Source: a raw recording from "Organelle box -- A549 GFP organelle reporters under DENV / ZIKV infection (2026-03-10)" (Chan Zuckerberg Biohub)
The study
Live A549 human lung adenocarcinoma cells, each well carrying one GFP-tagged organelle marker, were imaged in 3D every 6 h under Dengue virus, Zika virus or uninfected conditions. For this marker there are 16 Dengue fields, 16 Zika fields and 29 uninfected fields.

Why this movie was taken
It is one field of the Zika-treated well D5, part of a collection comparing organelle reporters across conditions; it was not chosen for its content. Left panel: GFP-tagged G3BP1, a marker for stress granules. Right panel: label-free phase of the same field, one plane, reconstructed from brightfield. Four frames, at 0, 6, 12 and 18 h after the first frame; filming began a few hours after virus was added, exact delay and dose not given. 0.353 µm per pixel. GFP is a maximum projection that may not span the full cell depth, reduced in size, shown at fixed contrast with gamma 0.7; the brightest parts can saturate. No channel reports which cells are infected. Cells can move, divide or detach unseen between frames. No correction for bleaching, drift or focus. Fields of one well may overlap and are not independent replicates.

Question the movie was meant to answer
Do the distribution and brightness of G3BP1, and the shape and number of cells, change over 18 h in a Zika-treated well, and how does this compare with uninfected and Dengue-treated wells?

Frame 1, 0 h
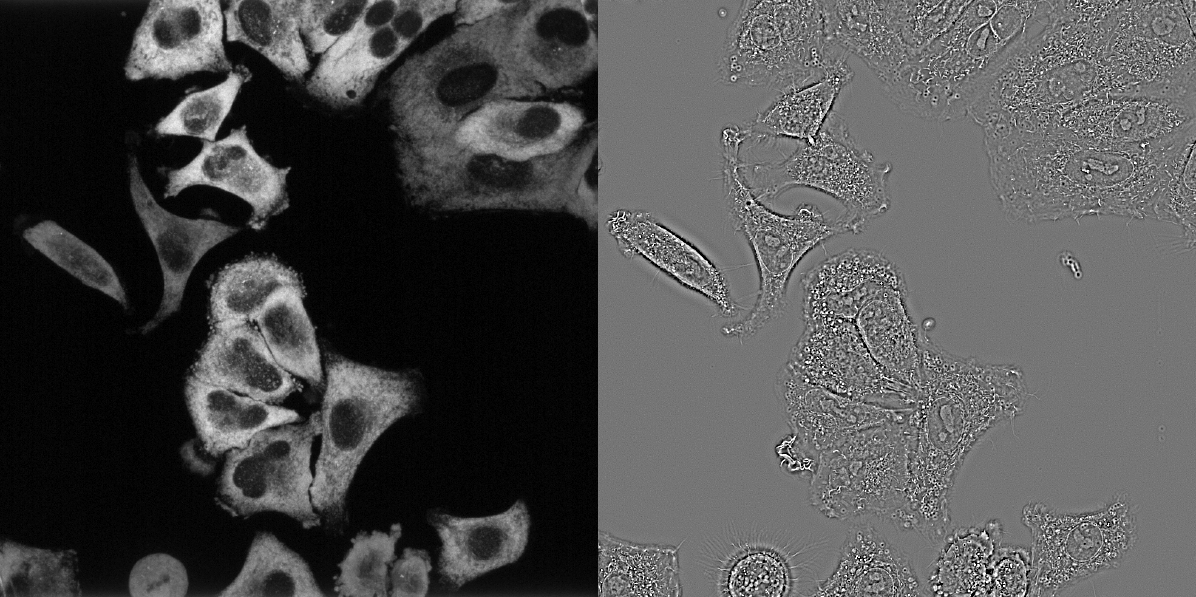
A549 lung carcinoma cells carry GFP-tagged G3BP1, an RNA-binding protein normally dispersed through the cytoplasm. In other work, stress kinases such as PKR, which senses double-stranded viral RNA, phosphorylate eIF2α and stall translation. Ribosomes run off, and G3BP1 condenses with the exposed mRNA into stress granules. Zika makes double-stranded RNA on ER-derived membranes, yet it is reported to limit granule assembly, partly because its capsid protein binds G3BP1 (PMC6613768). The experiment asks which outcome prevails, and whether the cells survive. A lack of granules would therefore not show that a cell is uninfected.

A few hours after virus was added, the cells look largely unstressed by this measure. G3BP1 fills the cytoplasm evenly and is largely excluded from the nuclei, with no large bright granules. Fine specks over a few nuclei could be small assemblies or cytoplasm projected from above, and beads along the upper edge of the central cluster are probably small membrane protrusions. Reporter level varies between neighbours, probably through unequal expression and cell thickness.

Most cells are spread in islands with open space around them. One has rounded up on radiating retraction fibres, and a dark bar across its middle, where condensed chromosomes exclude G3BP1, shows that it is almost certainly in metaphase. A blebbing pair of abutting cells further along the same edge may be finishing division or dying. Lobed and multiple nuclei are common in this cancer line and cannot be credited to Zika.

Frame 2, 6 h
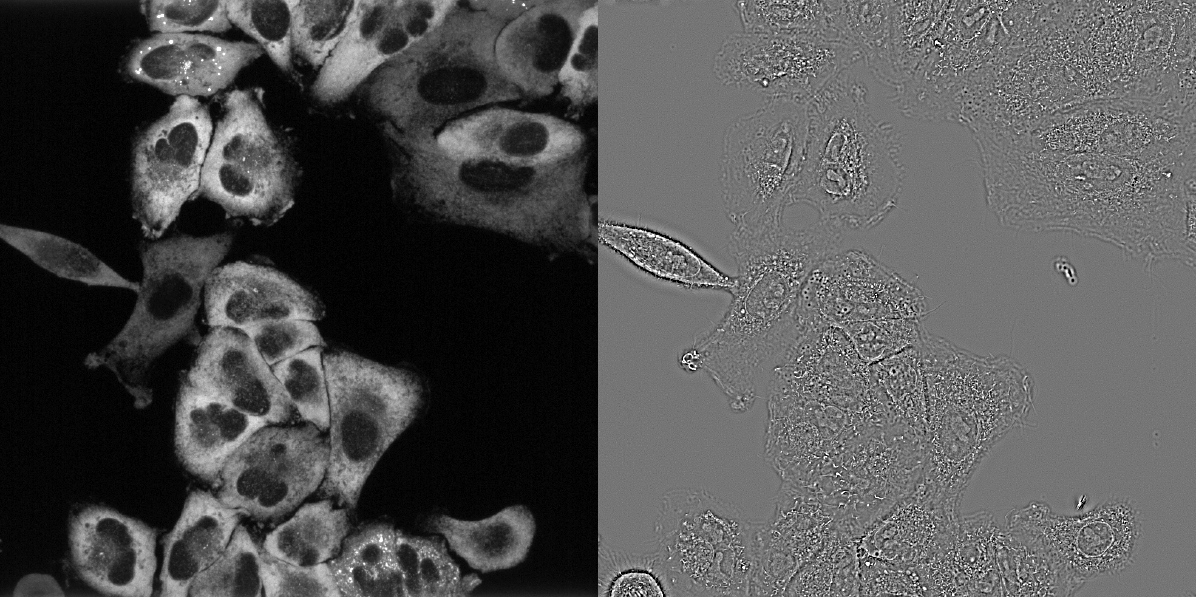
A minority of cells, about five, have now condensed G3BP1 into bright cytoplasmic foci, consistent with stress granules. They are the flattened cell at the upper left and its neighbour at the field edge, two adjoining cells with fragmented nuclei at the bottom, and the edge of a cell at the upper right. In the bottom two the foci are many, fine and irregular; in the flattened cell they are fewer and rounder. Most others, including cells touching these, keep G3BP1 dispersed, so the trigger seems to act within single cells rather than across the whole well. PKR sensing viral RNA in infected cells is a plausible cause. Failed division is a weaker one, because cells with fragmented nuclei in three uninfected fields show at most a few small G3BP1 specks, usually near the nucleus. Granules can also come and go within 6 h, so these may not be the only cells that formed them.

The population still looks healthy and growing. Two small cells lie where one stood in the central cluster, probably daughters, and the cluster has spread and lost its beaded edge. The two granular cells at the bottom lie where the blebbing pair was, so that pair probably survived and spread, perhaps as daughters of an abnormal mitosis. Other spread cells occupy the area of the metaphase cell, and another rounded cell sits at the bottom edge, though lineage cannot be traced.

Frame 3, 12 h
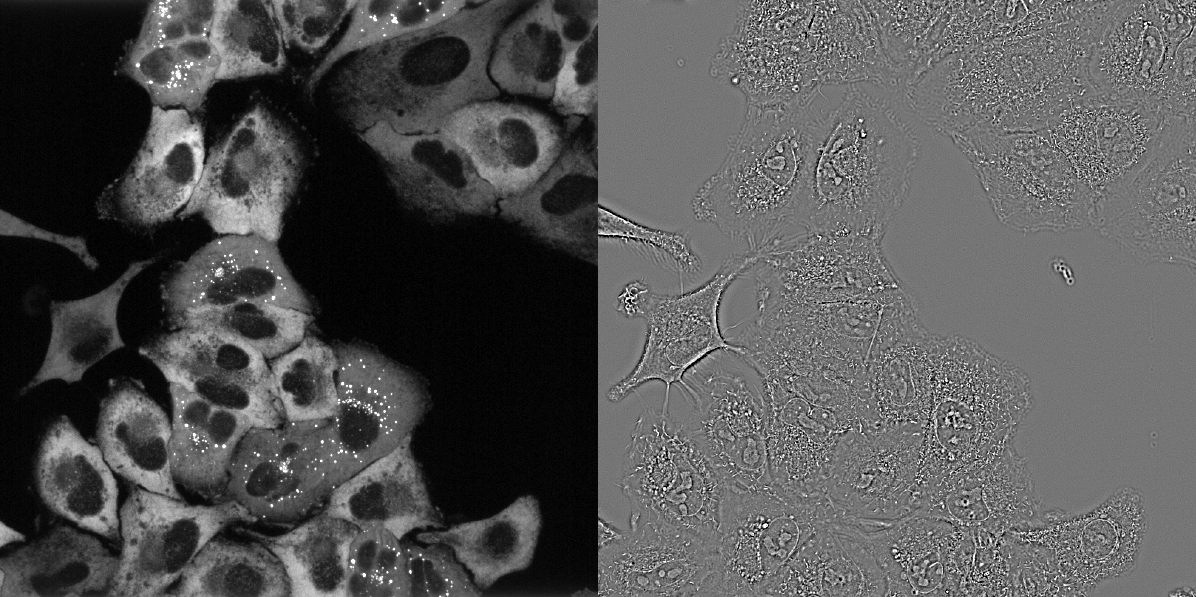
G3BP1 condensation has spread from a few cells to about nine. Four cells of the central cluster and one at the top edge, whose G3BP1 was dispersed at 6 h, now hold many bright foci, some scattered and some gathered beside the nucleus. In the bottom pair, many fine specks have given way to fewer, larger, rounder foci, as expected if small condensates fuse or ripen. The remaining cytoplasmic G3BP1 is smoother, and dimmer by roughly a third or more in several cells. Granules drawing down the soluble pool would do this. However, the foci hold under a tenth of the displayed GFP, a minimum because the brightest saturate, so flattening or reduced reporter synthesis probably contributes.

Cells pressed against them keep G3BP1 dispersed, so onset is still cell by cell. Staggered PKR activation as viral RNA builds up fits this timing, but infection is not shown. A second double-stranded RNA sensor pathway would also fit: in A549 cells, RNase L makes small, round G3BP1 bodies distinct from stress granules (PMC7008361), which this marker cannot separate. If these cells are infected, Zika is not fully blocking condensation.

No clear death accompanies this. Cells have moved in beside the cluster, while a granule-free neighbour has pulled away into a star shape on thin adhesions, probably through migration or retraction.

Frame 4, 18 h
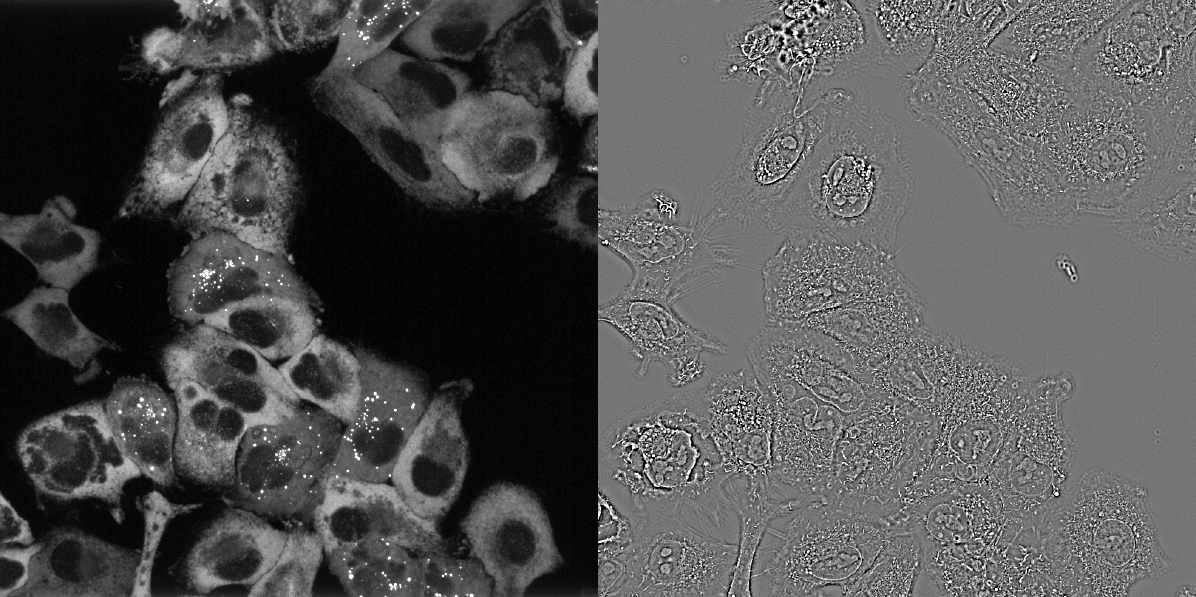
G3BP1 granules are now turning over cell by cell, and the first signs of cell damage appear. The cluster cell with the two-lobed nucleus has lost nearly all its bright foci. Its cytoplasm has turned grainier and only slightly brighter, by about a tenth, still well below its 6 h level. This fits exchange between granules and a soluble pool, but recovery is partial at most. Its left-hand neighbour, granule-free at 12 h, now holds foci in cytoplasm about half as bright. Other cluster cells keep theirs. In hepatitis C infection, granules cycle as PKR and the phosphatase subunit GADD34 oppose each other on eIF2α; something similar could operate here, but 6 h sampling cannot show cycles.

Beside the newly granulated cell, another has filled with large G3BP1-excluding vacuoles around its nucleus, without bright foci. Zika is known to cause ER-derived vacuolation (PMC6971992), though infection is unproven here. Smaller voids perforate a cell above the cluster, and a granule-free cell at the upper right has shrunk from its neighbours with ragged, void-filled cytoplasm. At the upper-left edge, a granule-bearing area has become blebbed and vesiculated, probably dying. Damage and granules therefore do not simply coincide, and most cells remain spread.

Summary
G3BP1 is normally dispersed in the cytoplasm. When translation stalls, it condenses with released mRNA into stress granules, which dissolve once translation recovers. At 0 h, cells held dispersed G3BP1 with no large bright granules. By 6 h, about five cells at the upper left, bottom and upper-right edge had formed foci. By 12 h, about nine cells held them, including four in the central cluster, and their remaining cytoplasmic G3BP1 was often dimmer. By 18 h, the cluster cell with the two-lobed nucleus had lost nearly all its foci and its cytoplasm had brightened slightly, while its left-hand neighbour had gained foci, so assembly and loss proceeded cell by cell. A granule-free cell had become heavily vacuolated, others carried smaller voids, and a granule-bearing area at the upper-left edge was blebbing and probably dying. Most cells stayed spread. PKR sensing viral RNA in infected cells would explain the staggered onset, but neither infection nor PKR activity was measured. Some foci could instead be RNase L-dependent bodies, which also contain G3BP1 (PMC7008361).

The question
The movie answers it partly. G3BP1 distribution clearly changes, from dispersed at 0 h to granular in about five cells at 6 h and about nine at 12 h; at 18 h the number is similar but the membership has shifted. Cytoplasmic brightness falls by a third or more in several granule-bearing cells and recovers slightly in one. Across the field, median cell brightness falls by about 15%, within the 3–18% fall in three uninfected fields, so that decline is not specific to virus. Cells spread, move and fill the lower field, and their number appears to rise by 12 h, although division and migration cannot be separated. Clear damage appears only at 18 h, in a few cells. This movie has no control of its own, but three uninfected fields from two wells showed no granule-filled cell at any time, only small specks. A second Zika field from the same well had granular cells by 6 h, and one Dengue field clearly did by 12 h. This links granules to the virus-treated wells, not to Zika in particular, and with one well per virus it remains suggestive.

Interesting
1. Reporter brightness did not predict granule formation. The two bright cells above the central cluster stayed free of large granules, but the two-lobed cell and one at the top edge, about as bright or nearly so at 6 h, formed foci by 12 h, as did much dimmer cells. Bright reporter-expressing cells in uninfected fields did not. Overexpression alone therefore probably does not trigger assembly (moderate confidence). Test by relating initial GFP to granule onset across all wells, with endogenous G3BP1 and phospho-eIF2α staining.

2. At 12 h, several granule-free cells had nuclei curved around a rounded zone of intermediate G3BP1. Zika is known to build replication compartments beside the nucleus (PMC13517270), so these could be infected cells. Their fates diverged: of two such cells at the lower left, one became heavily vacuolated and the other formed foci by 18 h, so the zone does not mark stable granule suppression. Curved nuclei also occur in uninfected fields (low confidence). Test with ER imaging and NS3 or double-stranded RNA staining, against uninfected cells.

3. The two-lobed cell dissolved its foci without visible damage. This could be translational recovery or viral disassembly (loss fairly sure, cause unknown). Test with minute-scale imaging, puromycin labelling and GADD34 inhibition; RNase L-deficient cells would show which kind of granule formed.

